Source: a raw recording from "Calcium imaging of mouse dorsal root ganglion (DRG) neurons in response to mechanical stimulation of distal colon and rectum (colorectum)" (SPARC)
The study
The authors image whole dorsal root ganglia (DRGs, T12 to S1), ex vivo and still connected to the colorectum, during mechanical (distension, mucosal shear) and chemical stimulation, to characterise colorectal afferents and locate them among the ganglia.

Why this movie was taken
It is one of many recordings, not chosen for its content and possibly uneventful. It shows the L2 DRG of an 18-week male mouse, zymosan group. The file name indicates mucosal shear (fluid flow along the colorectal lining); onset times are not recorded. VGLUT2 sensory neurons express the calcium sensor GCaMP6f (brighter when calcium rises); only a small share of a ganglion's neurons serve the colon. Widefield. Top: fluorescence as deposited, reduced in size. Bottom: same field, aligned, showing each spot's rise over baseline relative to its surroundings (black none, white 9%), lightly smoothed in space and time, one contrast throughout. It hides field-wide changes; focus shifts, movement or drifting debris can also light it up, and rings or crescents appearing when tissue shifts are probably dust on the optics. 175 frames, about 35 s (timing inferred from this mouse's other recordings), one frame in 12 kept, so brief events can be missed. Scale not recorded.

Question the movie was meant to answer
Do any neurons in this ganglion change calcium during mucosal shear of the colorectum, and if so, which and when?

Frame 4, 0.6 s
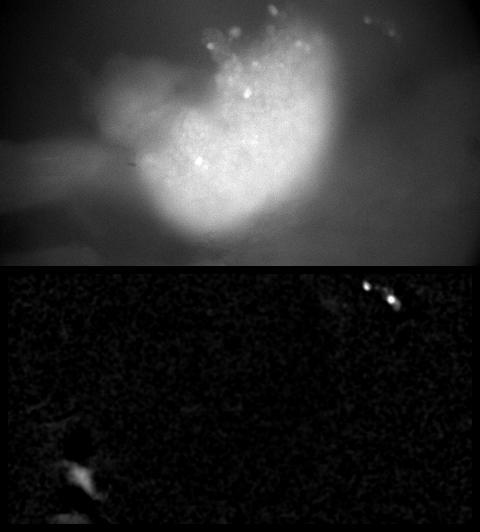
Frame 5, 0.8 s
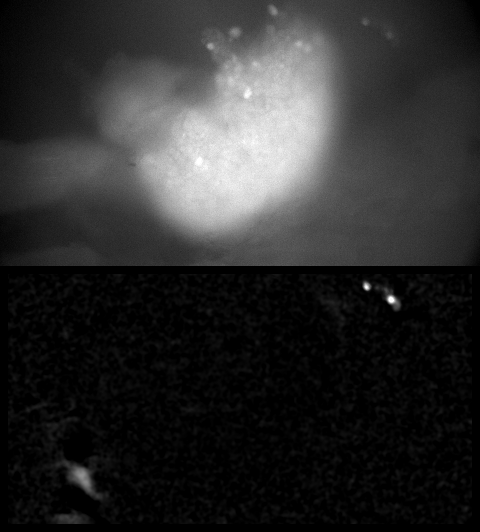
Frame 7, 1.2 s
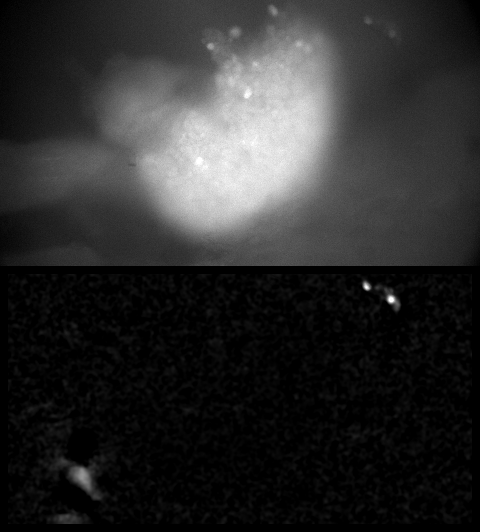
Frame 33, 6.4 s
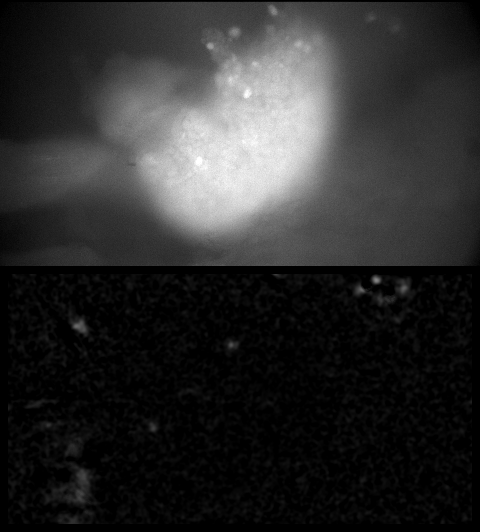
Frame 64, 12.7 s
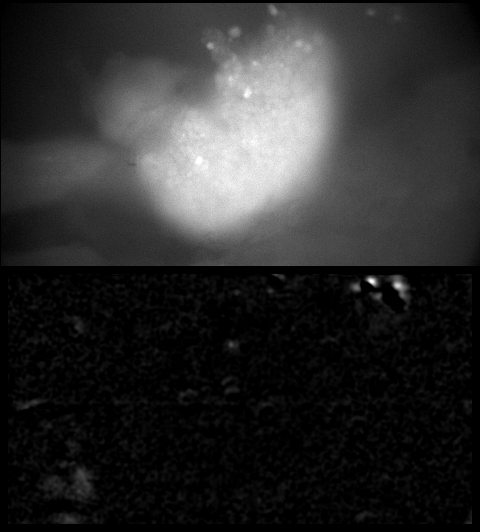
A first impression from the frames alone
A neuron rises as the tissue disturbance begins, then falls while the disturbance continues. Seen: the soma-sized rise starts at about 5.4–5.6 s with the motion, peaks at about 7–8 s, falls by about 9.7 s, has a weak second bump at 10–11 s and is absent afterwards, although rocking continues to 28 s. The amplitude does not simply follow displacement: the cell is bright at 7.8 s while the dust-like crescents are faint, and dimmer at 8.9 s when they are strong. Known: rapidly adapting mucosal afferents can fire at stimulus onset and then stop. Inference: this is the movie's best candidate for a shear-onset response. The climb of about 2 s is slow for a brief burst. A small dark mark lies close to this margin, so tissue sliding past a fixed blemish could also produce a local rise.

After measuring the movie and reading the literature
Flickering sensory neuron, not shown to sense flow
One nerve cell in this mouse ganglion really did brighten for about six seconds just as the tissue started moving, but it did not do so in the one repeat flow recording and brightened at other times in all three other recordings, so a flow response is not shown and occasional self-driven activity is somewhat more likely.

What cannot be tested comes first. Valve times, recording order, an unstimulated recording and a nerve block are all missing, so neither 'shear-evoked' nor 'spontaneous' can be proved here.

The first reader saw correctly. One soma-sized spot at the left margin of this L2 ganglion brightens from about 5.5 s, reaches roughly 5% at 7.2–8.0 s, falls to about 1% at 9.7 s, has a smaller bump at 10–11 s and is flat from about 12 s. It is a round blob fixed to the tissue. During the climb the ganglion moves by less than half a pixel; jerks come later. The dark mark moves with the tissue, control spots stay flat, and the rise is present before surround division. The second bump survives when the strongly displaced frames are left out. A calcium transient is very probable.

The shear-onset interpretation holds in 1 of 2 shear movies. In the repeat, the cell is silent at motion onset, yet brightens at 33.1 s, proving it visible in that plane. A transient occurs at this spot in 4 of 4 movies of the ganglion, and it is the only position in the mask of which that is true. It also brightens in both distension movies, but responds to the 60 mmHg step in only one of them. That Lyr1_2d event is the least secure, as displacement is large and a broad dip precedes it.

My preferred reading is a sporadically active neuron. A second soma supports it with a transient before any motion in the repeat shear movie. The timing test, however, is not comfortable: 2 of 5 onsets fall within half a second of a stimulus-motion edge (p 0.083), 2 of 4 with bumps merged (p 0.051), and the single shear-onset match has p 0.04, uncorrected and chosen after the fact. In the repeat shear movie flow may have lasted to about 27 s, and in Lyr2_2d the event follows pressure release by about 1.5 s, so unreliable on or off responses remain a serious rival. I put sporadic activity at 58% and an inconsistent mechanical response at 27%.

These counts concern one cell, plus one supporting cell, in one ganglion of one mouse; they say nothing about zymosan or about L2 afferents in general. The method paper, in the passages read and searched, does not mention spontaneous activity. Sporadic DRG transients in inflammation are published (PMC11017743), so little is new beyond one further example. The practical lesson is that one transient near stimulus onset should not be scored as a response without a repeat; the only repeat here disagrees.

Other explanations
1. Colorectal afferent with unreliable, habituating or delayed/off mechanical responses, about 27%. For: near-zero lag at shear onset in the main movie and at the largest step in Lyr1_2d (25.3 s); Lyr2_2d event 1.4–1.6 s after 60 mmHg release; p values above. The Lyr2_3s-S event may come about 6 s after flow stopped, if the small shift at 27.4 s marks flow off. Against: 1 of 2 at shear onset, 1 of 2 at the 60 mmHg step, none after shear ended in the main movie. Recording order is unknown, so habituation cannot be excluded.
2. Neuron excited by tugging of ganglion or nerve, about 9%. For: onset with motion. Against: flat in much larger displacements (12–20 px); the main climb precedes the jerks.
3. Motion, focus or blemish artefact in the main movie, about 3%. Against: shift <0.5 px in the climb, mark moves with tissue, soma-shaped, control spots flat. For: 32% of variance explained; in Lyr1_2d a broad −6 count dip (sigma 5.5) precedes the first bump, and referenced to the same-displacement trough its bumps fit as broad blobs (sigma 5.7), so that movie's event is the least secure.
4. Two different cells in the two planes, about 3%. Positions agree within about 1 px and widths match, but depth is unresolved.

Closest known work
Nearest opened: PMC11017743 (selected passages), in vivo GCaMP6s imaging of spontaneously active L4 DRG neurons in inflammatory pain; lidocaine blocked 91.9% of spontaneous transients; 7.9% of cells active in saline and 23.9% in mBSA arthritis by RISE. Same: sporadic DRG transients without stimulus. Differs: hind paw or joint, in vivo, with a nerve-block test that is missing here. What is left as new: only one more example, in an ex vivo L2 ganglion attached to colorectum.
PMC6513768 (opened): same lab and method, 791 L5–S1 afferents, shear and distension. Passages read give no spontaneous activity and no onset-then-stop shear response.
PMC7991386 (opened): method paper including L2; no unlocked activity in text read.
PMC12140901 (abstract only): clustered firing linked to vessel motion in injured DRG. PMC6288476 (not opened): review of colorectal spinal afferents.

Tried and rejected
My earlier statements corrected: 'about a coin flip' was an estimate; the computed null is in a check. 'About 20 s after rocking ended' for the Lyr2_3s-S event was too strong: ganglion displacement settles by about 13 s, but debris still moves and flow may have run to about 27–28 s. Lyr1_2d onset is about 25.4 s, not 25.8 s. Also: displacement and sharpness regression (32%); mark fixed on sensor, rejected; registration locked to dust, rejected, local tissue templates follow the global shift; width fits for cells (200,160) and (231,79) unusable; Lyr1/Lyr2 as one trial, rejected; dust crescents at (229,125), (188,127), (324,78), (268,139) discarded. In the 3-of-4 scan, (186,139) also passes but is one of these dust places.

